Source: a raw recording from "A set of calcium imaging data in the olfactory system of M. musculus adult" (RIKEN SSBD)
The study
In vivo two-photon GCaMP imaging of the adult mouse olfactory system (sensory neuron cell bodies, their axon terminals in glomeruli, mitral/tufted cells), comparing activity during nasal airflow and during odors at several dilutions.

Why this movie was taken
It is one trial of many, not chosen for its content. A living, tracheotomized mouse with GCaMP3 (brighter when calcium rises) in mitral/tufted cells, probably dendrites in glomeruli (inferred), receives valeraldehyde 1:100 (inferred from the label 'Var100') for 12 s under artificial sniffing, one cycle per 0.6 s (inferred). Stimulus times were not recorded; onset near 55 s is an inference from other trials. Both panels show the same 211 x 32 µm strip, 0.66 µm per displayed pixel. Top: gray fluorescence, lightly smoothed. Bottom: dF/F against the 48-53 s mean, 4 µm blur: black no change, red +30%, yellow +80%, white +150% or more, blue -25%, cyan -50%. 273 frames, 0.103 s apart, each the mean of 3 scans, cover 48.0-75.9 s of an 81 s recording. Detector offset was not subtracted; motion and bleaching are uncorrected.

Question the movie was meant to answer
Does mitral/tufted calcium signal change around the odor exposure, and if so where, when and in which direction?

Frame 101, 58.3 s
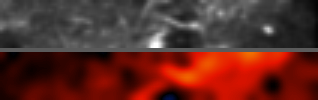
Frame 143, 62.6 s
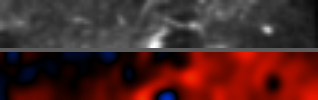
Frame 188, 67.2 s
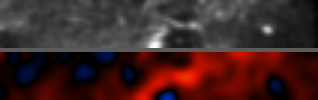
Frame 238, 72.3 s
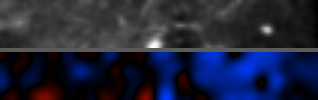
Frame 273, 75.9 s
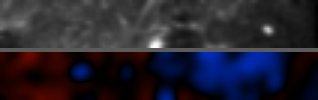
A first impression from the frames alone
After odor, the far territory falls below its airflow baseline and almost stops following the sniff. Frames: the territory crosses baseline near 67.4 s and stays about 10-20% below it to the end, more than 8 s. Its 0.6 s swing drops from about 10% before odor to about 2%, then regrows to about 6%. The upright oblique process keeps a swing of about 9% with unchanged timing, so the airflow probably did not stop. Known: indicator decay takes a fraction of a second, so it cannot hold a deficit this long. Inference: odor leaves the shared sensory input, or the tuft itself, less able to transmit airflow drive, through receptor-neuron adaptation, presynaptic inhibition or lasting tuft inhibition. That would be a cross-effect of odor on airflow coding. The notes report a similar dip in four trials, but not whether the loss of rhythm repeats.

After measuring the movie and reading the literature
After odor, one territory nearly stops pulsing with sniffs
In 4 of 4 recordings of one spot in a mouse's smell center, an area that responded strongly to an odor fell below its earlier resting level when the odor ended and almost stopped pulsing with the artificial sniff for a few seconds, while nearby areas lost less of their pulse; the cause was not tested.

First, what could not be tested: no blank-air trial, airflow trace, second odor, drug or axon-terminal recording is available. The cause is therefore open.

Mitral/tufted dendrites in this strip pulse every 0.6 s before odor. Valeraldehyde makes the far territory brighter and pulse about three times more strongly. When odor ends, it falls through baseline at 67.4 s and stays low to the end at 75.9 s. Its mean is 0.74 then 0.79 of baseline in the gray panel, and about -17% then -13% in the dF/F panel. Its swing goes from 0.078 to 0.012 and regrows to 0.045.

All 4 of 4 trials show the dip, the near loss of rhythm and its partial regrowth, which the first reader could not check. They are repeats of one field. Just after odor the swing is 9-18% of its earlier value. No pre-odor 1.8 s window was that weak. The highest post-odor value is under the lowest pre-odor value in 3 of 4 trials, but not in this movie. Brightness at each trial's start is stable, against bleaching. No far pixel is clipped, and the dF/F panel shows the same loss, so display does not make it.

Several measurements go against the reader's account. The oblique process is not spared: its swing falls to 58-74% in 4 of 4. The right edge falls to 27-41% and the left territory to 31-74%. The far territory loses most in 4 of 4, but later its difference from the oblique process is not significant (p 0.075). Inside the territory, deficit does not track odor response consistently (r -0.20 to 0.46). A modest fall in airflow at valve closure, amplified by a nonlinear tuft or indicator, remains possible.

I favor (inference, about 70%) a neural after-effect of odor. Sensory adaptation, presynaptic inhibition and tuft inhibition cannot be separated. Simple loss of indicator sensitivity does not predict that swing regrows 2.2-3.7-fold in 4 of 4 while the mean changes by at most 0.055, though a steep curve could contribute.

The nearest paper opened, PMC13066794, reports seconds-long suppression of odor-excited mitral/tufted dendrites after odor. The dip is thus a known kind of event. What may be new is the loss and regrowth of the airflow rhythm; I did not find it in the passages read. The likely source, Iwata et al. 2017, could not be read and may show it. Blank-air trials with a flow sensor are the deciding test.

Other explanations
1. Airflow weakens when the odor valve closes: about 20% as the main cause, 40% as a contributor. For: all four regions lose swing in 4 of 4 trials, and the right edge regrows with the far territory. Against: period stays near 0.60 s and oblique keeps 58-74%. A threshold-like tuft could amplify a modest flow drop.
2. Indicator nonlinearity at low calcium: about 25% as a contributor. For: mean and swing fall together, and means rise slightly in 3 of 4 trials as swing regrows. Against: swing regrows 2.2-3.7-fold in 4 of 4 while the mean changes by only +0.029, +0.007, -0.008, +0.055. A steep indicator curve is still not excluded.
3. Focus or drift: under 5%. 2D drift is real (0.35-3.5 px in y) but starts before odor end; dip survives registration. A small reproducible z shift is not excluded.
4. Bleaching: under 3% (F0 stable across trials).
5. Blood-volume absorption: under 10%. Spot in the territory is 0.89-1.04; it drops about 10% in two windows of this movie, so a small part is possible.
6. Motion-made oblique swing: about 10%; phase is nearly uniform across columns and motion at 0.6 s is 0.01-0.05 px.
7. Display or averaging: under 3%. No far pixel sits at the black floor or white ceiling, and the same loss is in the dF/F panel (0.14-0.20 of pre-odor swing). Averaging 3 scans acts equally before and after odor. An 81 s recording is cut at 75.9 s, so full recovery is not seen. Spatial averaging could cancel pulses of opposite phase; not tested.

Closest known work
PMC13066794 (passages opened) is nearest: mitral/tufted glomerular dendrites imaged with GCaMP6f; post-odor patterns are anticorrelated with odor patterns for seconds, partly from suppression of odor-excited units. Same: suppression of odor-excited dendrites after odor. Different: no airflow-locked swing in the passages read. Its authors say sensory adaptation alone cannot explain their dynamics, which counts against a purely sensory cause. Left as possibly new: the loss and regrowth of the airflow-locked swing.
PMC4585128 (passages opened): 30 s odor lowers later odor responses for minutes, attributed to peripheral adaptation; probed with odor, not clean air.
PMC8059884 (passages opened): suppressed mitral/tufted calcium is usually accompanied by reduced glutamate input; window ends 0.5 s after odor.
PMC6597857 (passages opened): artificial inhalation; clean-air responses rare; no loss of rhythm after odor in passages read.
PMC7378796 (passages opened): sniff-locking without odor; no post-odor loss in passages read.
PMC3027679 (passages opened): airflow-driven M/T rhythm, 5 s post-stimulus recorded; no post-odor loss in passages read.
Patterson et al. 2013 (odor afterimage), cited in PMC13066794: not read.

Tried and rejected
A check failed (unsupported registration option), redone in a check. Not sufficient alone: 2D drift, bleaching, a fully stopped airflow, motion-made oblique swing, display clipping. Withdrawn: that the oblique process is unaffected; that post-odor peaks stay below pre-odor troughs in all trials (3 of 4 by the absolute minimum); that the deficit map follows odor gain in detail (fails inside the territory; the first maps of a check shared a baseline, redone). Post-odor phase lead of the far territory (relative to oblique, -34 to -38 ms before, -61 to -171 ms just after) is not claimed: the swing is near noise. The process across the gap also loses swing (to 0.20-0.34) but its mean has late steps that may be drift, so it was not a control. PMC4299258 and PMC3767520 could not be opened and a last search was refused.

